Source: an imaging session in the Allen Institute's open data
# A motor cortex neuron that burst at rest but seldom when its activity could earn water

For four minutes before its task began, a mouse sat under a microscope while one neuron in its motor cortex produced a dozen large bursts. That neuron was then put in charge of a water spout: the more active it was, the faster the spout approached. Such a neuron usually becomes more active within minutes. This one averaged little more than a third of its resting activity and showed no lasting gain with practice. Its resting activity would have earned water about as often as the mouse did in the task.

Its neighbours followed the task closely. Some reported single small movements of the spout, some were active during licking, and some started as licking stopped. Many rose more at the start of a trial if the last one had brought water. One cell that had been active almost continuously at rest fell silent for three and a half minutes and then came back. The session shows a circuit that carried information about feedback, action and recent reward, yet did not raise the activity of the one cell that mattered.

## The circuit and the experiment

Layer 2/3 of primary motor cortex is a network of interconnected excitatory and inhibitory neurons. It receives input from sensory cortex and thalamus and drives the deeper layers that send commands towards the brainstem and spinal cord. A brain-computer interface tests how flexible this network is by making reward depend on one chosen cell, the conditioned neuron. In a study of this task in ten mice, conditioned neurons raised their activity 2.2-fold between the first trials and the fortieth while most neighbours changed little (Daie and colleagues, bioRxiv, 2026).

Here, two-photon imaging followed 24 hand-picked cells about 125 micrometres deep in a five-month-old male mouse. Its excitatory neurons made the calcium indicator GCaMP6s. Activity is given as ΔF/F, the rise in fluorescence relative to baseline, so that 1 means a doubling. The indicator is slow, and its signal outlasts the spikes that cause it by a second or more.

Each trial began with the spout, or port, withdrawing, followed 0.18 seconds later by a tone. Whenever the conditioned neuron exceeded a threshold, the port could step 0.68 millimetres closer, with a delay of about 70 milliseconds. Nine steps within ten seconds made a hit, and a lick then released water. Anything less was a miss. After every trial the rig triggered one to three seconds of blue light, whose target is not recorded, and then waited for the conditioned neuron to be quiet.

The mouse performed 75 trials in 17 minutes. Its earlier training is unknown, and its licks and the motion of its brain are the only movements available here. All numbers below come from this one session unless another source is named.

## The conditioned neuron did less in the task than at rest

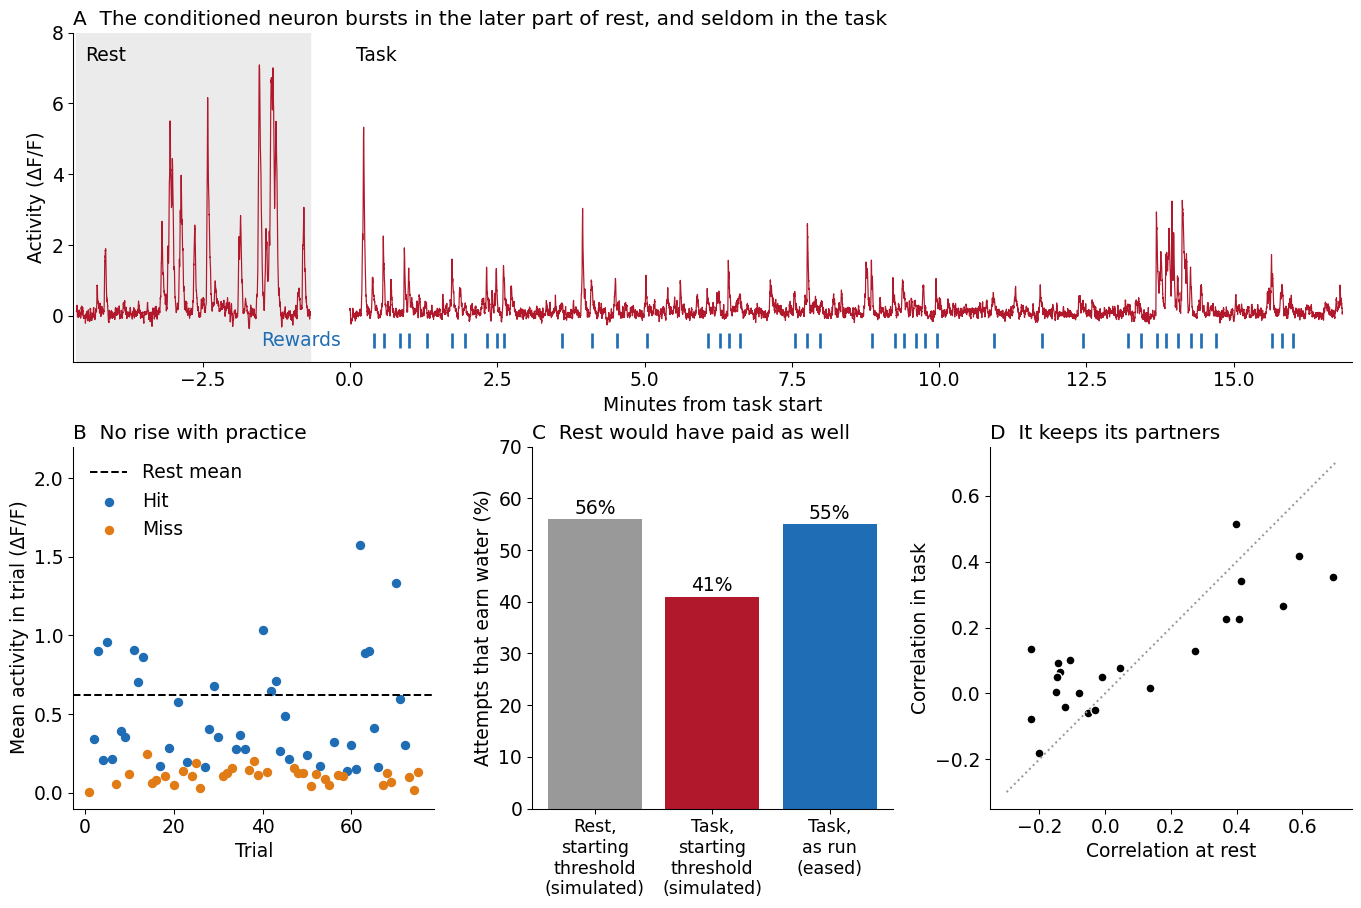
The conditioned neuron averaged 0.62 ΔF/F at rest and 0.23 during the task (panel A). Bursts above 2 ΔF/F came 3.0 times a minute at rest and 0.5 times a minute in the task. The difference rests on one bursty spell of two and a half minutes, which no equally long stretch of the task approached. For the first 85 seconds of rest the neuron averaged only 0.12, so it could be quiet without any task.

Practice changed little. The mouse scored 14, 14 and 13 hits in successive blocks of 25 trials, and the neuron's average activity per trial in those blocks was 0.33, 0.30 and 0.33 (panel B). This held even though the experimenter eased the threshold from 0.61 to 0.50 and finally to 0.44 ΔF/F.

A simulation of the port, which reproduces the outcome of all 75 real trials, shows what the resting activity was worth. At the starting threshold, 56% of ten-second stretches of rest would have earned water, against 41% of the task's trials. With the easier thresholds the mouse actually achieved 55% (panel C). Four minutes of bursty activity gives only a rough estimate, but there is no sign that the task improved on it.

The cell had not faded: its baseline brightness stayed within about 3% throughout. Nor had the whole circuit gone quiet, since 17 of the 24 cells were more active in the task than at rest. It was also not chosen on the strength of those twelve resting bursts, because it had been designated before the first of them.

My guess is that this neuron takes part in some movement or internal state that comes and goes in an idle mouse and is rare in one waiting for water. The blue light, which belonged only to the task, could also have contributed. It seems to have had some effect, since the cells as a group rose by about 0.1 ΔF/F around the moment it ended.

## Weak activity and optical noise together earned the water

The typical hit came from a small event, peaking at 1.0 ΔF/F, whereas resting bursts reached 7. The fluorescence also jittered from one image to the next by about 0.22 ΔF/F, so the final threshold lay only two standard deviations of noise above baseline. About one port step in five occurred while the neuron was otherwise close to baseline, below 0.15 ΔF/F.

In simulation, noise alone essentially never earned water. It did supply an average of 1.4 of the nine steps at the starting threshold and 4.1 at the final one. With the jitter smoothed away over a quarter of a second, the same neural activity yielded 13 hits instead of 41. Most rewards therefore needed both a real rise in activity and noise to carry it over the line.

Reinforcement can strengthen an activity pattern only if rewards distinguish it from other patterns. Here they still did: the neuron averaged 0.50 ΔF/F on hits and 0.11 on misses, and all three large bursts that began during a trial won it. The other large bursts fell between trials, and modest events earned most of the water, so there may have been little pressure to produce more. The mouse may also simply have needed more than 17 minutes.

## The conditioned neuron kept its partners

At rest the conditioned neuron often burst together with three other cells, with correlations of 0.55 to 0.68, beyond what traces shifted in time produce by chance. In the task these correlations fell to between 0.27 and 0.43, but the pattern survived. Across all 23 neighbours, coupling to the conditioned neuron at rest predicted coupling in the task with a correlation of 0.82 (panel D above).

Shared responses to the port and to licking explain little of this. With those responses removed, the three partners still correlated with the conditioned neuron at 0.30 on average, and the other cells at 0.05. The group probably shares input or is interconnected, and the task seldom recruited it strongly.

It did so once late in the session. For about 33 seconds, some fourteen minutes in, the conditioned neuron averaged five times its usual task activity, and one partner about nine times its own. Three consecutive trials were won in under two seconds each. Yet these rewards left no gain in the two and a half minutes that remained. The neuron's activity while it controlled the port averaged 0.19 before the episode and 0.15 afterwards, and six of the remaining eleven trials were misses.

## Cells active at rest shut down for minutes, then returned between rewards

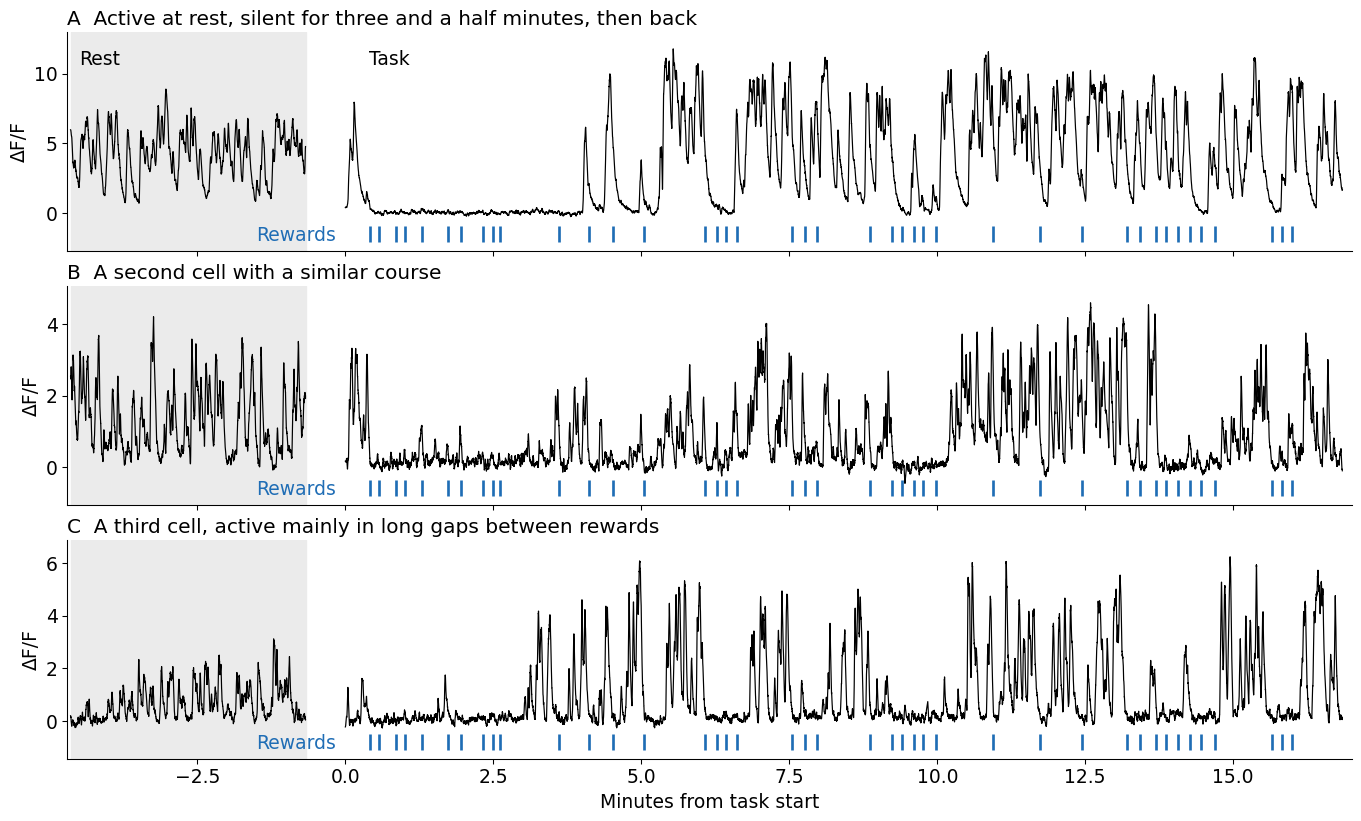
The largest change in the session belonged to a cell with no control over the port. It was active, above 1.5 ΔF/F, for 92% of the rest period. Around the time of the first reward it fell silent, and it stayed so for three and a half minutes, averaging 0.02 ΔF/F against 4.2 at rest. It then returned in a few isolated bursts and was active for 80% of the last eleven and a half minutes (panel A). A second cell followed a similar course, from 1.35 at rest to 0.28 and back to 1.00 (panel B).

After its return, the first cell was suppressed only briefly around each drink. Its activity fell after 23 of 27 rewards, on average from 4.7 to 1.9, and typically resumed about six seconds after the water. Trials that ended without water produced no such fall. The long early silence was more than a string of these short pauses, because it persisted through a full minute without any reward.

A third cell tracked dry spells (panel C). After the first four minutes, it averaged 0.14 ΔF/F just after water and about 2 once twenty seconds had passed without any. Early in a trial it was five times more active after a miss than after a hit, 2.7 against 0.55. This may simply reflect time since water.

A cell drifting out of focus could mimic a long silence, and the brain did move more then. It was jolted in depth in 14% of measurements during the silence, against 3% in the later period and none at rest. However, at moments when the brain sat in nearly the same position, the first cell averaged 0.05 during its silent period and 5.4 later.

Suppression of this kind has a precedent. In the whisker region of motor cortex, more than half of layer 2/3 neurons are inhibited when a mouse whisks (Sreenivasan and colleagues, Neuron, 2016). My guess is that these three cells favour stillness or low arousal, and that the first rewards roused the mouse for several minutes. The mouse still drank for about three seconds per reward after they returned.

## A new trial raised activity more after a hit than after a miss

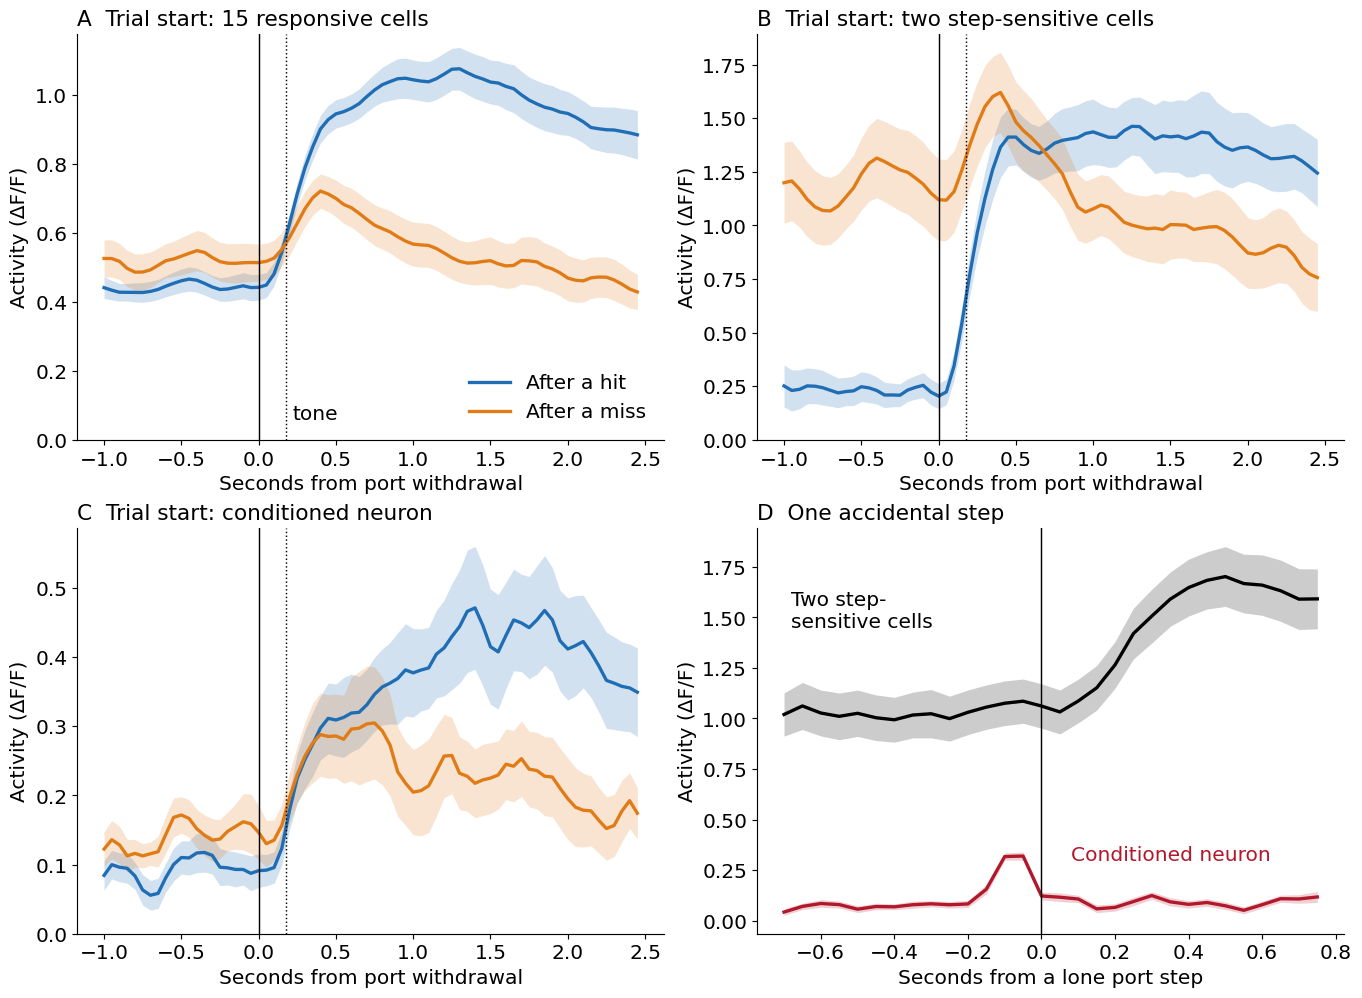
After a hit, the start of the next trial excited 15 of the 24 cells, by an average of 0.53 ΔF/F over the following second. After a miss the same cells gave a small, brief response averaging 0.10, which only one sustained reliably over that second (panel A; shading shows standard errors). The tone was the same in both cases. The rise began 0.15 to 0.2 seconds after the port started to withdraw, just as the tone sounded, so the withdrawal is the more probable trigger.

The average hides different behaviours. After a hit, the next trial came about seven seconds after the water, and eight of the 15 cells began it less active than after a miss. Two of these, which also responded to single steps of the port, started at 0.23 after hits and 1.19 after misses, and reached about 1.3 either way (panel B). Their larger rise was a return from the lull that followed drinking. Only six cells reliably reached a higher level after hits. Three of them started from similar levels, 0.36 and 0.28, and reached 1.02 after hits but 0.35 after misses.

The port has farther to travel after a hit, but distance seems an incomplete explanation. After eight near misses, which left it only one or two steps short, the 15 cells rose by 0.16, about a third as much as after hits. A general glow from surrounding fibres is also unlikely, since the temporarily silent cell described above showed essentially no signal at these moments.

The conditioned neuron rose by 0.24 after hits and 0.11 after misses (panel C), although starting trials only when it was quiet inflates both figures. The port took 3.8 steps in the first two seconds after a hit, against 2.2 after a miss. Success may thus give the next trial a head start, but the evidence is marginal once runs of similar trials are allowed for (p = 0.07). The outcome did not reliably differ: 61% of trials after hits succeeded, against 48% after misses.

A recent drink may make some cells more responsive, or the mouse may react more vigorously when a spout it has just used is pulled away. A port at the mouth may also touch the face differently as it leaves. These possibilities cannot be separated here.

## A few cells registered single steps of the port

When a neuron drives a device, it is hard to tell whether its neighbours are helping to move the device or responding to it. The noise in this session offers a way to separate the two. On 89 occasions the port took one isolated step while the conditioned neuron was nearly quiet, usually triggered by a momentary flicker in its fluorescence.

Three cells answered these largely accidental steps with rises of about 0.4, 0.6 and 0.7 ΔF/F, far beyond their changes at comparable moments without a step. The two strongest rose sharply about 0.2 seconds after the step (panel D above). The weakest was the second of the cells that shut down early in the task, so stillness alone cannot describe it. The dry-spell cell did the opposite and dropped by about 0.2. The step response showed no detectable decline over the session.

The conditioned neuron itself gained little: about 0.1 at most, even counting steps that were quickly followed by others. Feedback about a movement smaller than a millimetre therefore reached this patch of cortex, but did not set off a strong loop in which each step provoked the next. In the published version of the task, a pole on the port lets the whiskers sense its position, so touch is a plausible route. The sound of the motor, or a twitch in response to it, would fit as well.

## Different cells marked licking and the end of licking

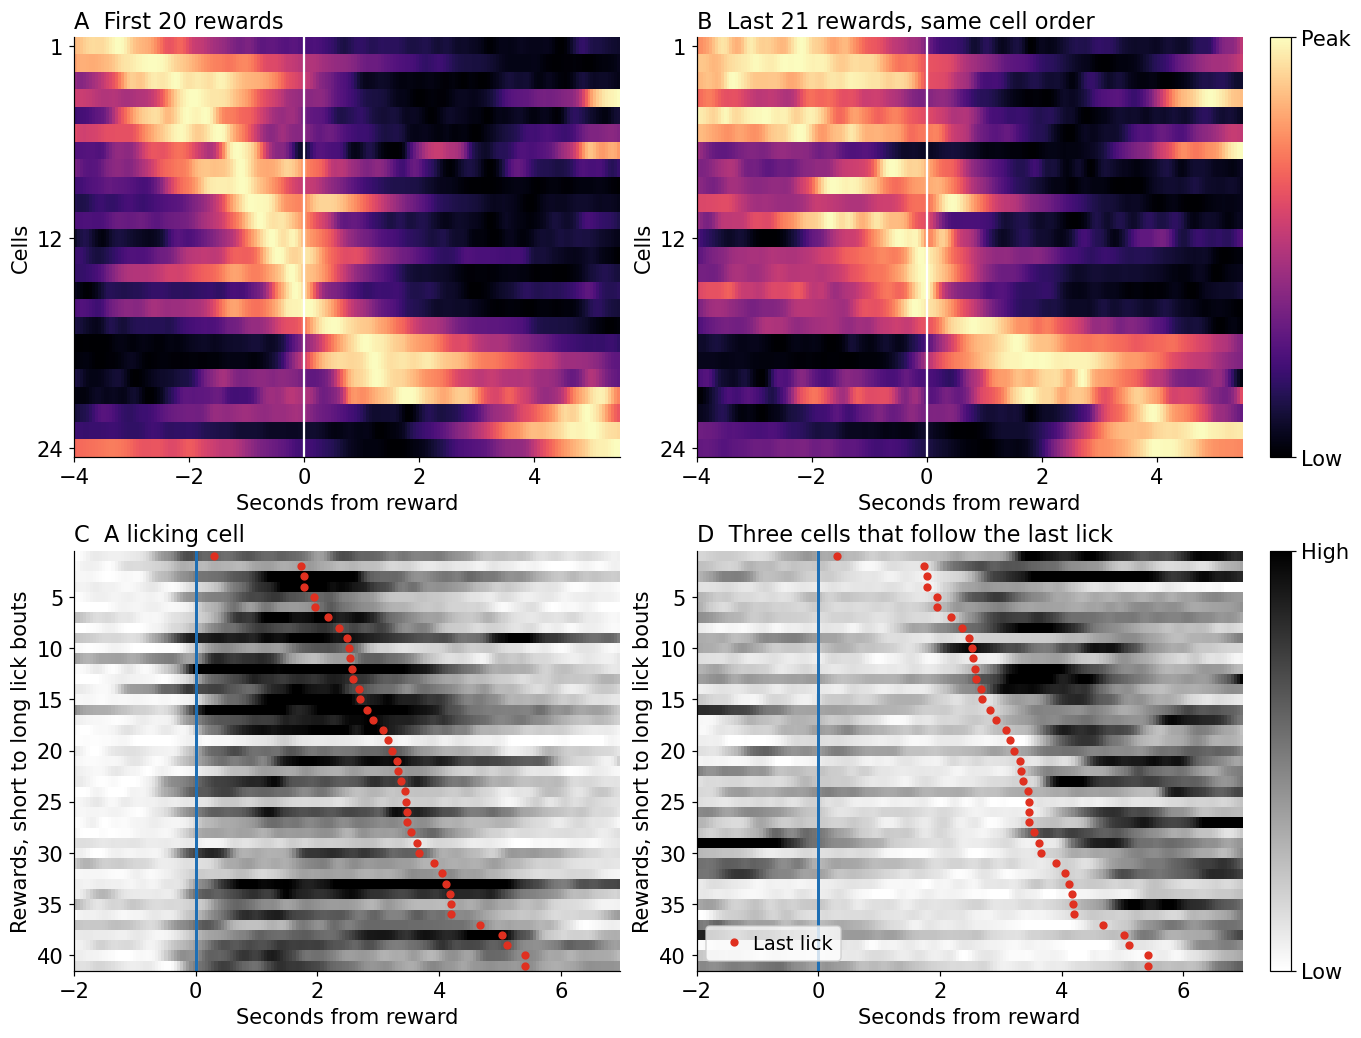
Around each reward, activity passed from one set of cells to another (panels A and B, with each cell scaled to its own range). Eleven of the 24 were more active than usual in the second before water, as the port closed in. Licking then ran at seven licks a second for a median of 3.3 seconds. By three to five seconds after the water, twelve cells had fallen well below their usual activity, typically to about 40% of it.

Three cells rose with licking whether or not water came. The clearest was almost silent at rest, rose by 2.5 ΔF/F with rewarded licking (panel C), and rose by 2.1 during ten unrewarded bouts. It therefore reflects the action or the tongue's contact more than the water.

Three other cells became active as licking ended (panel D). Each responded on 23 to 30 of the 41 rewarded bouts, typically starting 0.1 to 0.4 seconds after the last lick. For every extra second that the mouse licked, their onset came 0.6 to 0.85 seconds later. They thus followed the animal's behaviour more closely than a fixed delay from reward or the timing of the blue light. Another cell usually started about half a second before the last lick.

Cerebellar Purkinje cells are known to change their firing before licking bouts end (Gaffield, Sauerbrei and Christie, eLife, 2022). One of the three cortical cells nearly always came too late to be a command to stop. The other two preceded the last lick in roughly a third of their responses, so with a slow indicator their order is uncertain. These cells may accompany whatever follows, such as swallowing, grooming or a shift of posture, or rebound from inhibition during licking.

This sequence was stable. A cell's time course around the first 20 rewards matched that around the last 21 with a median correlation of 0.87. Alternate rewards gave 0.91, and arbitrary times gave 0.05. Strength could still change while timing held: the clearest licking cell grew from 2.6 to 3.7 ΔF/F between the two halves, a gain that the conditioned neuron never showed.

## What this session suggests

These cells had stable roles around reward, but their activity also depended on recent history over seconds and on a slower state lasting minutes. Much of it remains unexplained. On held-out trials, the timing of trial starts, rewards and licks accounted for a median of 10% of a cell's variance, and 53% in the clearest licking cell. Brain motion accounted for a median of about 2% or less, but a quarter or more in the cell with the long silence. Unmeasured movements of the face and limbs probably explain part of the rest.

The cells were few and hand-picked, so their proportions do not describe layer 2/3 as a whole. The session does suggest that abundant spontaneous activity need not make a neuron easy to condition. This one entered the task with large bursts and a consistent group of partners, and reward did not make those bursts more common.

